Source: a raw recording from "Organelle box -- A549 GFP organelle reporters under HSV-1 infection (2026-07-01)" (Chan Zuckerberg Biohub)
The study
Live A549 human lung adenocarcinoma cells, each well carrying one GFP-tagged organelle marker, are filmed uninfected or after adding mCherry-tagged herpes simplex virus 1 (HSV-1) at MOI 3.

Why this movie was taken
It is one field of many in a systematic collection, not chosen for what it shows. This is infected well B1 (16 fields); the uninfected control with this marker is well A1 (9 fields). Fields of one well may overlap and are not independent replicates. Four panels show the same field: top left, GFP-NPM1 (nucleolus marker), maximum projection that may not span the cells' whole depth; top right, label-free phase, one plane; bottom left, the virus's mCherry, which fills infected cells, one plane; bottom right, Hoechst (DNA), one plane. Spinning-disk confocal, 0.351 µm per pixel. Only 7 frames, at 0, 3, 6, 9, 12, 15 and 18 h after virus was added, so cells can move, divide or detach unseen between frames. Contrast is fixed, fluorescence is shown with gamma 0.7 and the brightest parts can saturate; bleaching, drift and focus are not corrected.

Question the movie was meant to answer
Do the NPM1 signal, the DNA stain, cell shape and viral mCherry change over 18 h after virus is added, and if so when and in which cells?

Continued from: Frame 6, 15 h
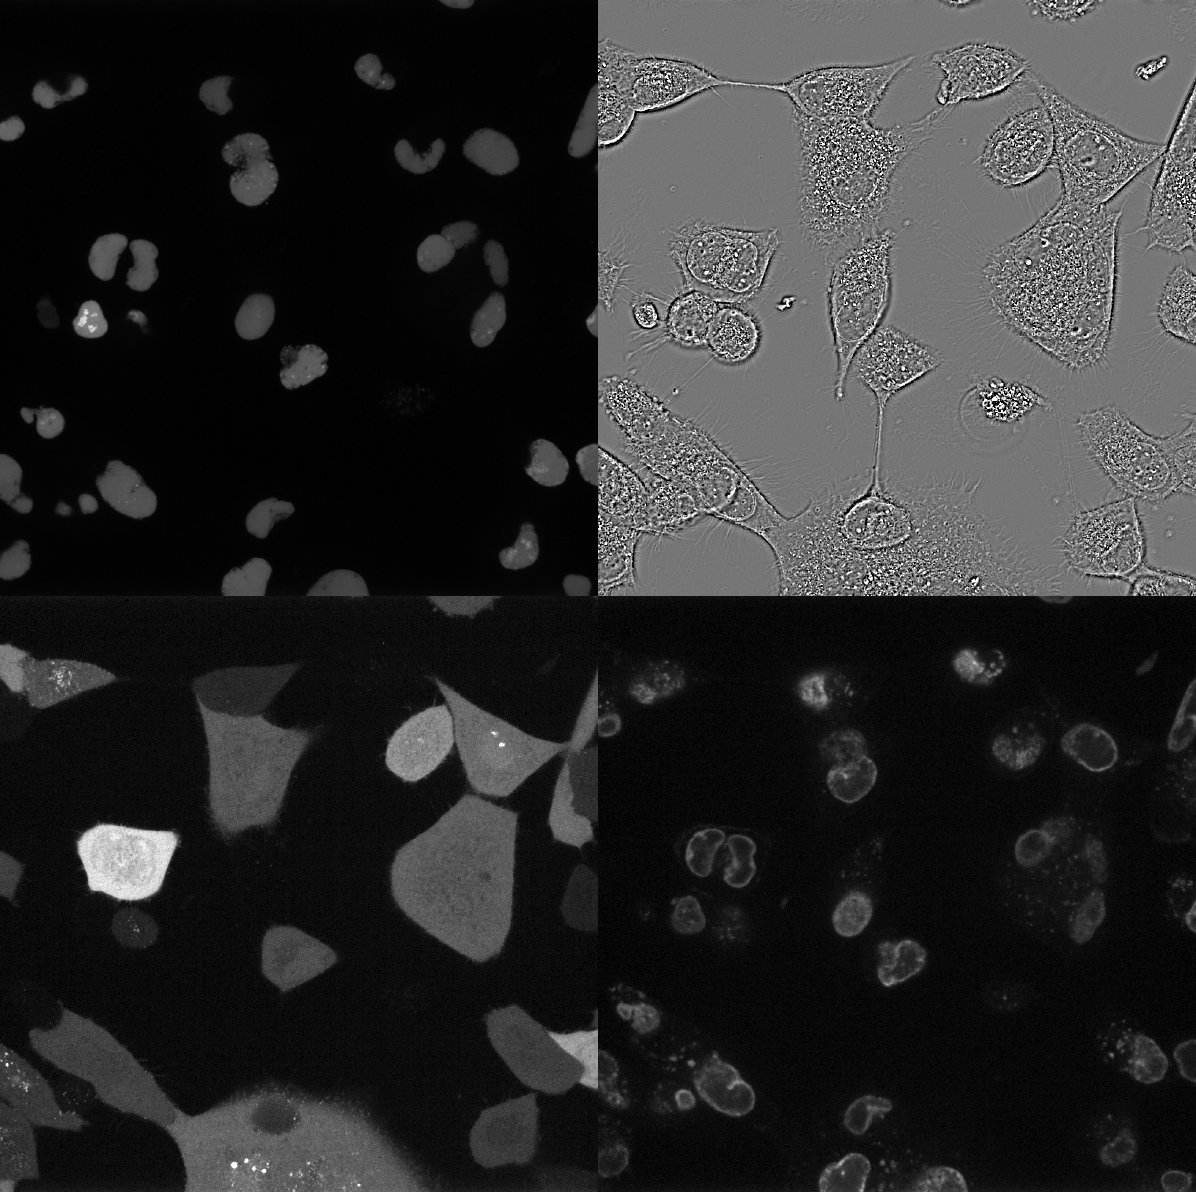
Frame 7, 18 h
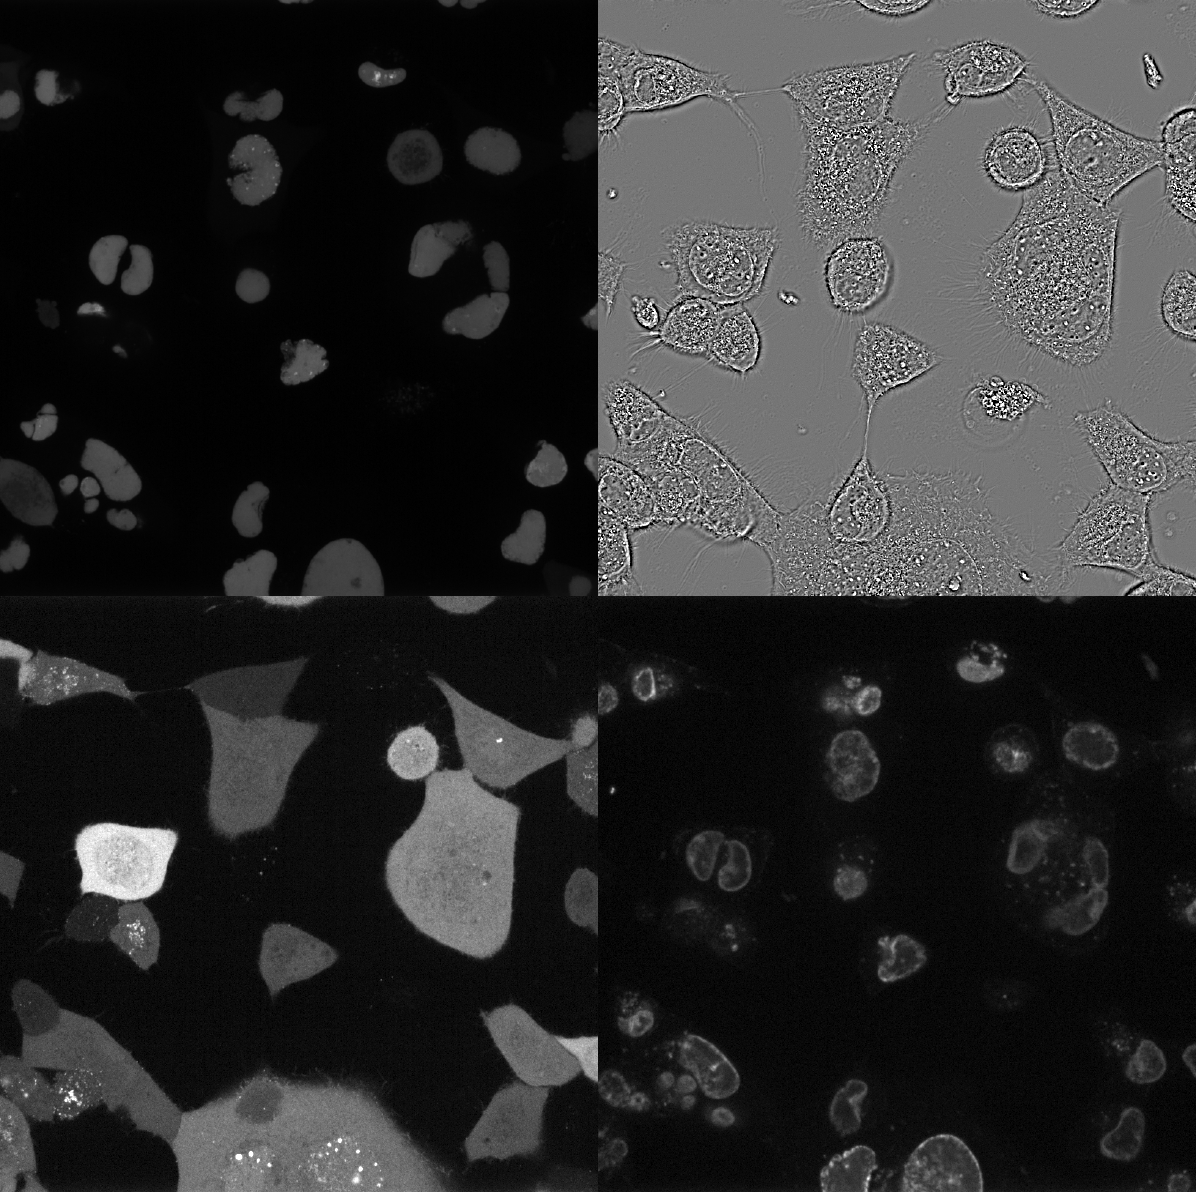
Infection is still advancing, and in a few cells NPM1 now seems to be escaping the nucleus altogether. The round positive cell beside the multinucleate mass has swapped its NPM1 crescent for weak signal filling the cell around a central DNA patch; its total NPM1 has hardly changed, so the protein has spread rather than been newly made. A lower-left positive cell also has NPM1 out to its outline. Nuclear envelope failure or leakage is plausible. Mitosis could still explain the round cell, but in another field of this well, spread positive cells are flooded with NPM1 at 18 h while their nuclei keep rimmed, undivided chromatin. Reporter bleed-through is unlikely, since the brightest mCherry cell keeps NPM1 nuclear.

The mCherry-negative partner of the 15 h pair is now weakly positive, with bright NPM1 only in a narrow cap, so its retained nucleoli probably marked a delay, not escape. A lower-right positive cell has also lost its granules, whereas a mCherry-negative cell near the top keeps bright ones. The lobed-nucleus cell has rounded again, still dispersed and mCherry-negative.

The multinucleate mass is brighter but still uniform, its rimmed nuclei clearer, consistent with a syncytium. The mCherry puncta already present over the nuclei at the lower edge have multiplied, perhaps viral assemblies.

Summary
NPM1 is held in nucleoli by exchangeable binding to RNA and protein, while HSV-1 takes over the same nucleus for its own DNA replication. At 0 h the A549 cells were spread, lacked mCherry and mostly had bright nucleoli. By 3 h many nucleoli were fading or dispersing, with only a trace of reporter in two cells. At 6 h the paired-nucleus cell was clearly mCherry-positive, with uniform nuclear NPM1 and chromatin at the nuclear rim, probably displaced by viral replication compartments. The sheet was already opening, including around reporter-negative cells. At 9 h mCherry rose steeply in early cells and new cells became positive; by 12 h most expressed it. At 15 to 18 h expression deepened, late-retained nucleoli failed and rimmed chromatin spread. Infection was asynchronous: one reporter-negative cell kept nucleoli at 18 h and another had dispersed NPM1 since 9 h. Most positive cells remained attached; the one probable death, by 9 h, lacked mCherry. In two uninfected fields nucleoli stayed bright, no mCherry appeared, and the cells kept spreading and dividing until the sheet closed; here the number of nuclei did not rise.

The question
Largely answered for the population, partly for single cells. All four readouts change, and none does so in the two uninfected fields examined. The median nucleolar-to-nucleoplasmic NPM1 ratio falls from about 4.4 at 0 h to 3.1 at 3 h, 1.9 at 9 h and 1.3 from 12 h, against 4.5 to 5.3 throughout in uninfected cells, so bleaching is not the cause. A second infected field follows the same course. Retraction is widespread by 6 h. mCherry is just detectable in two cells at 3 h and clear at 6 h. Chromatin margination appears at 6 h in the paired-nucleus cell and in more positive cells from 9 to 18 h, never clearly without mCherry. NPM1 dispersal does not have a fixed order: it preceded the reporter in the upper spread cell (uniform at 3 h, mCherry a trace at 9 h), ran alongside it in the long lower cell (9 to 15 h) and mostly followed it in the bright-nucleolus neighbour (12 to 15 h). The paired-nucleus cell cannot settle the order, since its nucleoli were weak at 0 h. Dispersal and rounding also occur without mCherry; whether those cells are infected, or stressed by the inoculum, is open. The 3 h gaps leave exact timing uncertain.

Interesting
1. The group around the large nuclear pair became one evenly mCherry-filled body with several nuclei (12 to 18 h). It could be a virus-induced syncytium, although the pair may already have shared a cell. Moderate confidence. Test by mixing cells with two cytoplasmic colours, with a membrane marker and frequent imaging.

2. NPM1 filled one round positive cell around a central DNA patch at 18 h, and perhaps a lower-left cell. This could be nuclear envelope failure, mitosis or NPM1 export. Another field of the well shows spread positive cells flooded with NPM1 around rimmed, undivided nuclei at 18 h, which favours leakage or export over mitosis. Moderate confidence that late NPM1 escape occurs, low for its mechanism. Test with lamin and condensed-chromatin (phospho-histone H3) markers, 5 to 10 min intervals and z-stacks.

3. mCherry puncta appeared in some cells by 12 h, lay over both nuclei at the lower edge by 15 h and were more numerous there at 18 h. They could be viral assembly sites, if the tagged protein enters particles, or reporter aggregates or cytoplasmic vesicles above the nucleus. The puncta are certain; their identity is not. Test with z-stacks, capsid and ICP8 staining, and a viral DNA polymerase inhibitor.

